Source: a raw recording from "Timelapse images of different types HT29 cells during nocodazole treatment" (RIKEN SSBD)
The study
The authors film cultured human HT29 colon carcinoma cells, which form apical cell-cell junctions poorly, while nocodazole depolymerises their microtubules. The collection has seven recordings: DIC movies, and spinning-disc confocal movies of myosin light chain, F-actin (with or without alphaE-catenin siRNA) and RhoA activity.

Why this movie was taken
It is the RhoA activity recording of the set. Cells express a Raichu-type RhoA FRET biosensor (RaichuEV); only expressing cells are visible, so dark areas may contain other cells. Nocodazole dose is inferred to be 10 µM. The time of addition is not recorded; it is inferred to be within the first few frames. One full-field panel in the authors' pseudocolour, with no colour scale. By inference, hue is the FRET ratio (violet-blue low, cyan and green intermediate, yellow and orange high RhoA activity) and brightness is sensor amount. The ratio range is unknown and single-pixel speckle is likely noise. Spinning-disc confocal, 60x oil, 0.27 µm per pixel; single plane or projection unknown. 14 frames, 2 min apart, 0 to 26 min after the first frame.

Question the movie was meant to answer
Does the RhoA FRET signal, or the shape of the expressing cells, change during nocodazole treatment, and if so when and where?

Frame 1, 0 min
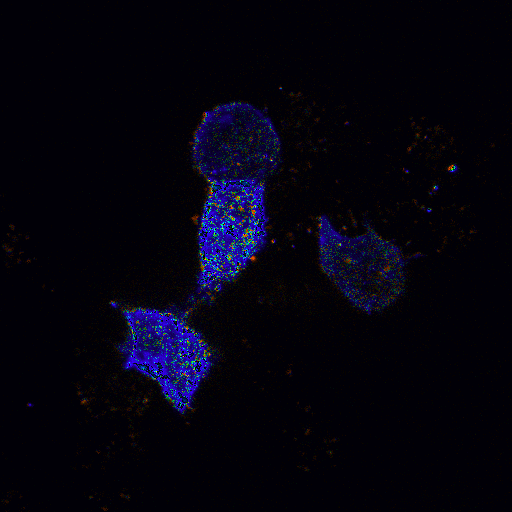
HT29 colon carcinoma cells carry a RhoA switch that sets how hard their actomyosin cortex pulls. GEFs load RhoA with GTP, GAPs turn it off, and active RhoA works through ROCK to raise myosin light chain phosphorylation and through formins to build actin. In other cells, intact microtubules hold GEF-H1 inactive; nocodazole releases it, RhoA switches on and the cell contracts. This experiment asks whether that happens here, in cells that assemble apical junctions poorly. The Raichu sensor folds into a high-FRET form when its RhoA moiety binds GTP, so its ratio reports the local balance of GEF and GAP activity.

At this starting point RhoA activity appears mostly low: the low-ratio signal dominates all four expressing cells, and the scattered higher values are largely single-pixel, so they probably reflect noise rather than signalling domains. Three cells form a chain: a rounded cell abuts an elongated one, which tapers into a thin bridge toward an angular cell. The fourth stands apart, with pointed corners flanking a concave edge. Those corners and concave edges suggest adhesions anchoring cells under some basal tension. The round cell may be weakly spread or mitotic; the frame cannot tell. Its dimness means less sensor in the imaged plane, not less RhoA activity.

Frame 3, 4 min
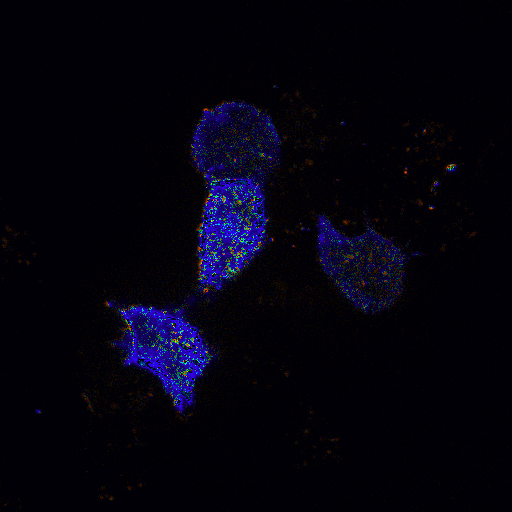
RhoA has not visibly switched on across these cells: all four still read mostly low, with scattered high pixels and no growing domain. The high values along one flank of the elongated cell are absent at 2 min and return at 4 min, so they are better read as edge noise than as cortical activation.

Shape changes slightly in the two brighter cells. The elongated cell's tapered end becomes blunter as the bridge to the angular cell dims, mostly within the first 2 min, suggesting that cytoplasm is withdrawing from the link; a small focus shift could do the same. The angular cell's lower tip narrows between more concave flanks, and fine spikes stand out more clearly on its opposite side. Its anchored corners hold, so its cortex is probably pulling gently between adhesions. The round and isolated cells keep their outlines. Nocodazole usually takes minutes to dismantle microtubules, so a GEF-H1 response may still be pending, and ordinary protrusive activity could explain these changes.

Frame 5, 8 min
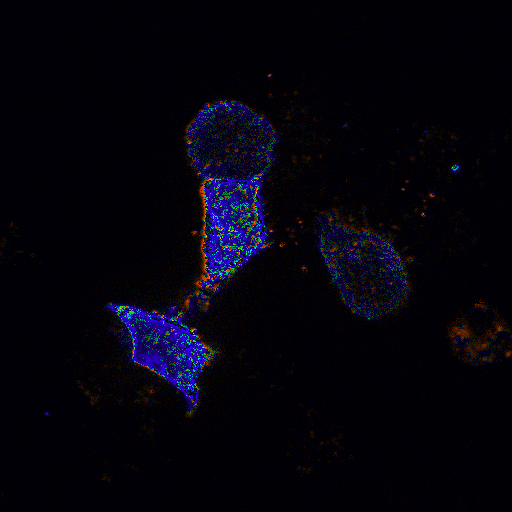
The angular cell probably begins to contract between 6 and 8 min, having barely changed until then. It covers about 6% less area and draws into a concave-sided shape pinned at sharp corners. Its spiky margin is replaced by a faint, smoother sheet beyond the new concave edge, so a thin lamella may also be leaving the imaged plane. Cortical actomyosin pulling against held adhesions would produce the shape, and GEF-H1 release from dissolving microtubules could drive it. The elongated cell hollows slightly along its flanks but covers no less area, so its contraction is doubtful. The link between them reappears as bleb-like swellings, weakening my earlier idea that its cytoplasm had withdrawn.

RhoA now reads high along one whole flank of the elongated cell and in the link. High edges increase in all four cells at once, but on different sides, while interiors stay mostly low. A cortical RhoA rise would fit; a single sideways channel shift would not explain every edge, though cell movement between exposures or a plane change could. The isolated cell becomes oval as dim, high-reading material fills its concave edge. It covers nearly a fifth more area, the opposite of contraction, and a faint rounded body appears beyond it. A focus shift, perhaps at drug addition, could therefore explain part of this abrupt change.

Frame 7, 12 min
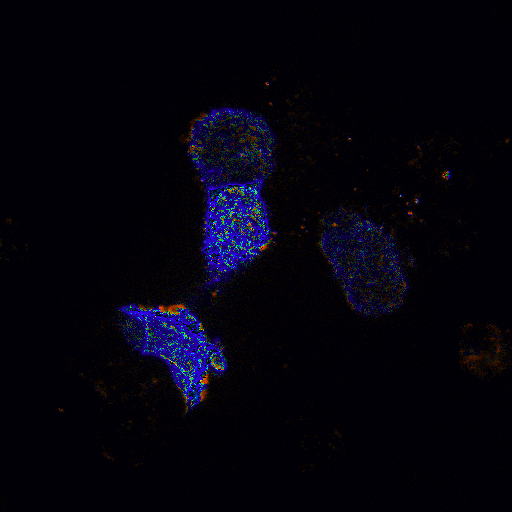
The angular cell is now probably under enough cortical tension to bleb. Its sharp upper corner is drawn inward by 2 to 3 µm and its concave edge deepens. Its opposite side, still a blunt corner at 10 min, carries a rounded outgrowth by 12 min, and its upper margin bulges. Blebs form when actomyosin pressure pushes membrane off a weakened cortex, and their appearance within two minutes fits that better than a spreading lamella. The order is familiar: endothelial cells losing their microtubules contract first and bleb 2 to 10 min later (PMC7339229). Microtubule loss releasing GEF-H1 could supply this contractility, but neither is visible here.

RhoA reads high in patches along the bulging margin and near the lower tip, while most of the cell stays low. In other cells RhoA helps rebuild cortex in retracting blebs; equally, membrane moving between channel exposures would give false high edges. The elongated cell's high rim is gone by 10 min, so it was not sustained activation. Scattered high values inside the dim round cell have about doubled since 6 min, but they are mostly single points in a weak signal. The elongated cell changes little more, although the swollen link fades to a faint trace. The isolated cell loses its remaining pointed corner, perhaps by releasing an adhesion.

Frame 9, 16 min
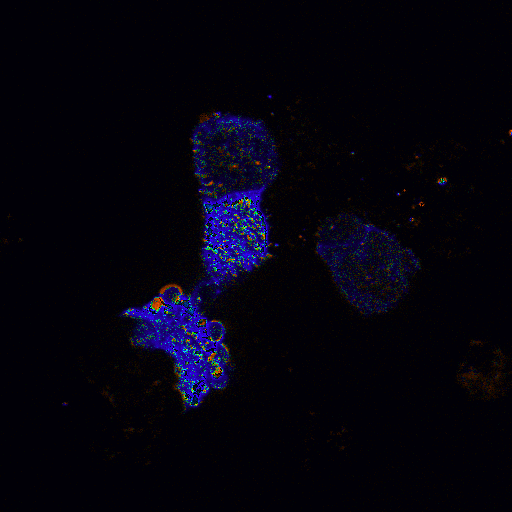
The angular cell is now blebbing vigorously, which strengthens the earlier bleb reading and points to high cortical contractility. One main outgrowth at 12 min becomes several round blebs by 14 min, and a rearranged set crowds the upper and outer margins by 16 min. In endothelial cells losing their microtubules, blebs expand for about 30 s and retract over about 2 min (PMC7339229), so these frames probably catch mostly different blebs rather than the same ones growing. The sharp upper corner slides in about another micrometre by 14 min, then holds, and the concave edge persists. Adhesions there, perhaps with an actin bundle, probably yield a little before resisting, while pressure escapes elsewhere.

RhoA reads high throughout two blebs at 14 min, but mainly in outer crescents at 16 min. RhoA-driven cortex rebuilding could contribute, yet fast membrane expansion between channel exposures would produce the same pattern. The cell body stays mostly low, so no cell-wide RhoA rise is evident.

The elongated cell does not bleb, so the response differs between neighbours. Its link becomes clearer again. The round cell shifts toward it by more than a micrometre, although the angular cell's lower tip and the isolated cell stay nearly in place, so the chain may be starting to pull together. The isolated cell broadens on one side.

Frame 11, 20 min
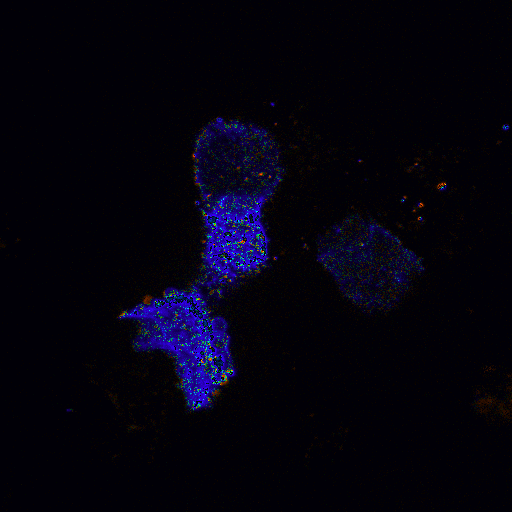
The chain of cells is drawing together while the angular cell keeps blebbing. The link between the elongated and angular cells widens from about 2 to 6 µm between 16 and 20 min. The round cell moves a further 1.5 µm toward its neighbour, and the sharp contact line between them blurs. The isolated cell and the angular cell's lower tip stay nearly in place, so this is not whole-field drift. Contraction along the chain would pull the cells together, although a spreading protrusion could fill the link.

The angular cell's blebs change within the 2 min frame interval. Most of those lining its outer flank at 16 min are gone by 18 min, leaving one near the lower end, and a fresh row of smaller blebs occupies the flank and upper margin by 20 min. Loss of blebs while the cell stays spread suggests retraction, which in other cells needs actin and myosin to reassemble beneath the detached membrane. The sharp corner and concave edge hold, so adhesions probably still bear tension.

RhoA reads high throughout one upper-margin bleb at 18 min, but most of the new blebs at 20 min read low. High RhoA is therefore not a constant feature of blebs: it may mark only a brief stage of cortex rebuilding, or membrane caught moving between exposures. The cell body remains low. The elongated cell still does not bleb, and its scattered high values thin out rather than build.

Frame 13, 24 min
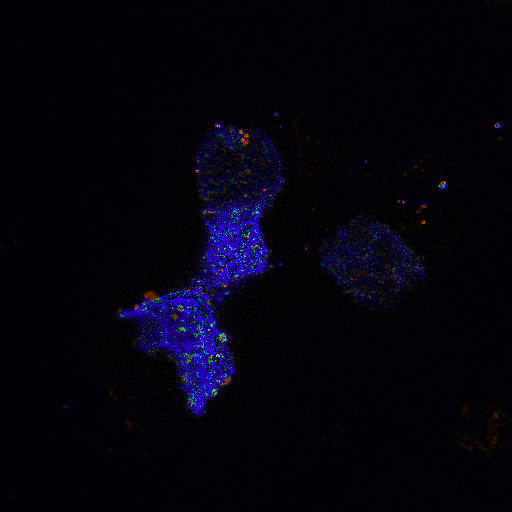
The angular cell keeps blebbing in bursts, so its cortex is probably still cycling between membrane detachment and rebuilding. By 22 min large blebs bulge from its upper margin and outer flank, small ones line its lower end, and its lower flank juts into a corner. By 24 min most have shrunk or gone, the flank is smoother and the lower tip tapers. The sharp upper corner and concave edge hold, so adhesions probably still resist tension.

RhoA reads high in many of these blebs, but the flank site read low at 20 min, high in an outer crescent at 22 min, and only in a small remnant at 24 min. The upper-margin site reads high in all three frames. Recurrence there slightly favours local RhoA activity, although repeated fast expansion between exposures could mimic it. The cell body remains low.

The chain draws together further without blebbing in the other two cells. The link widens to nearly 8 µm, and the round cell moves about another micrometre toward the elongated one and stretches slightly. The bright part of the elongated cell shortens, with a dim collar where the sharp contact had been. Tension along the chain would fit, but overlap of the two cells could also blur their contact. The round cell shows a few high spots at its far margin, too brief to interpret.

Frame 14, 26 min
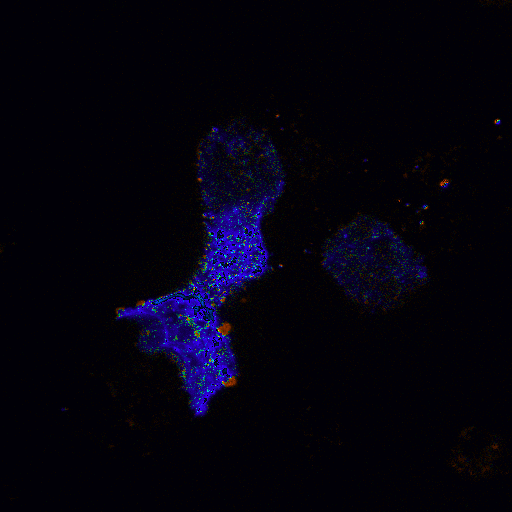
The angular cell is still blebbing at the end of the recording, so its cortex probably remains contractile and locally weak. On its outer flank, the small upper remnant swells into a round bleb and the lower bleb enlarges, while the large upper-margin bleb shrinks away. The sharp corner and concave edge persist, so anchorage still appears to hold.

Both flank blebs read almost uniformly high. However, drifting fragments outside the cells show mixed high and low values, and a very faint cell nearby reads mostly high, so movement and weak signal could both produce such values. This weakens my suggestion at 24 min that recurrence favours local RhoA activity.

The link continues its widening, reaching about 8 µm and now nearly as bright as the cells it joins, without blebbing, and the round cell's high spots vanish. The round cell's far edge lies about 5 µm nearer the chain than at 10 min, while the isolated cell has not shifted with it, so the chain has probably contracted as a unit. Overall, RhoA shows no sustained cell-wide rise; vigorous blebbing occurs in one of four cells, and without an untreated control nocodazole remains only the probable cause.

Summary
RhoA, switched on by GEFs and off by GAPs, drives cortical contraction through ROCK, myosin and formins. In other cells, microtubule loss frees GEF-H1, which activates RhoA. Here four main expressing HT29 cells begin with mostly low RhoA readings, and their corners and concave edges suggest anchored tension. Shapes change little until 6 to 8 min, when the angular cell draws inward by about 6% in area. The isolated cell instead gains nearly a fifth as its concave edge fills; a focus shift may contribute. The angular cell's sharp corner slides in by 3 to 4 µm between 8 and 14 min, then holds. This cell bulges by 12 min, has several blebs by 14 min and keeps blebbing in bursts to 26 min, with blebs turning over between frames, so pressure probably pushes membrane off weak cortex. The other three cells do not clearly bleb, but the chain pulls together: from about 12 min the round cell moves some 5 µm toward its neighbour, and the link to the angular cell widens from about 2 µm at 14 to 16 min to 8 µm at 26 min. High RhoA readings come and go at edges and in blebs, while cell bodies stay mostly low.

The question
The movie answers partly. Shape clearly changes: the angular cell draws inward between 6 and 8 min and blebs from about 12 min, plainly at 14, 16, 20 to 22 and 26 min, and the chain compacts from about 12 min onward. RhoA shows no sustained cell-wide rise. Scattered high values increase modestly around 8 to 16 min, most in the dim round cell, then fall; by 26 min the two bright cell bodies read lower than at 0 min. Local high readings appear at edges of all four cells at 8 min, strongest along the elongated cell's flank and gone there by 10 min, and in blebs from 14 min, as outer crescents at 16 min and nearly whole blebs at 26 min. Movement between channel exposures, a plane change or weak signal could produce these. Without a control, a recorded addition time or visible microtubules, nocodazole remains only the probable cause.

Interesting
1. Only the angular cell blebs vigorously, although its linked neighbour has similar sensor brightness. The quiet cells may be late rather than resistant: in a companion DIC recording at 20 µM, cells start blebbing one after another between about 6 and 25 min, some rounded cells stay smooth, and one cell is already irregular in the first frame. Cortex-membrane attachment, GEF-H1 level or cell-cycle stage could set the delay, which is a guess. Film many cells for an hour with tubulin and myosin markers and an untreated control, then add a ROCK inhibitor.

2. Bleb readings vary: outer crescents at 16 min, mostly low at 20 min, nearly uniform highs at 26 min. RhoA may act briefly during cortex rebuilding, but confidence is low because drifting fragments also read high. In endothelial cells losing their microtubules, blebs expand for about 30 s and retract over about 2 min (PMC7339229), too fast for these frames. Image both channels simultaneously every few seconds, with F-actin and a sensor that cannot bind effector.

3. The link between the two brightest cells fades, swells briefly at 8 min, then widens steadily after 14 min as the round cell moves in and its sharp contact with the elongated cell blurs. Contraction transmitted through the contacts would fit, but myosin and junctions are not visible; the link could be a remnant of division, an adhesive tether or overlapping protrusions. Z-stacks with membrane, cadherin and midbody markers, plus photobleaching across the link, would distinguish these.

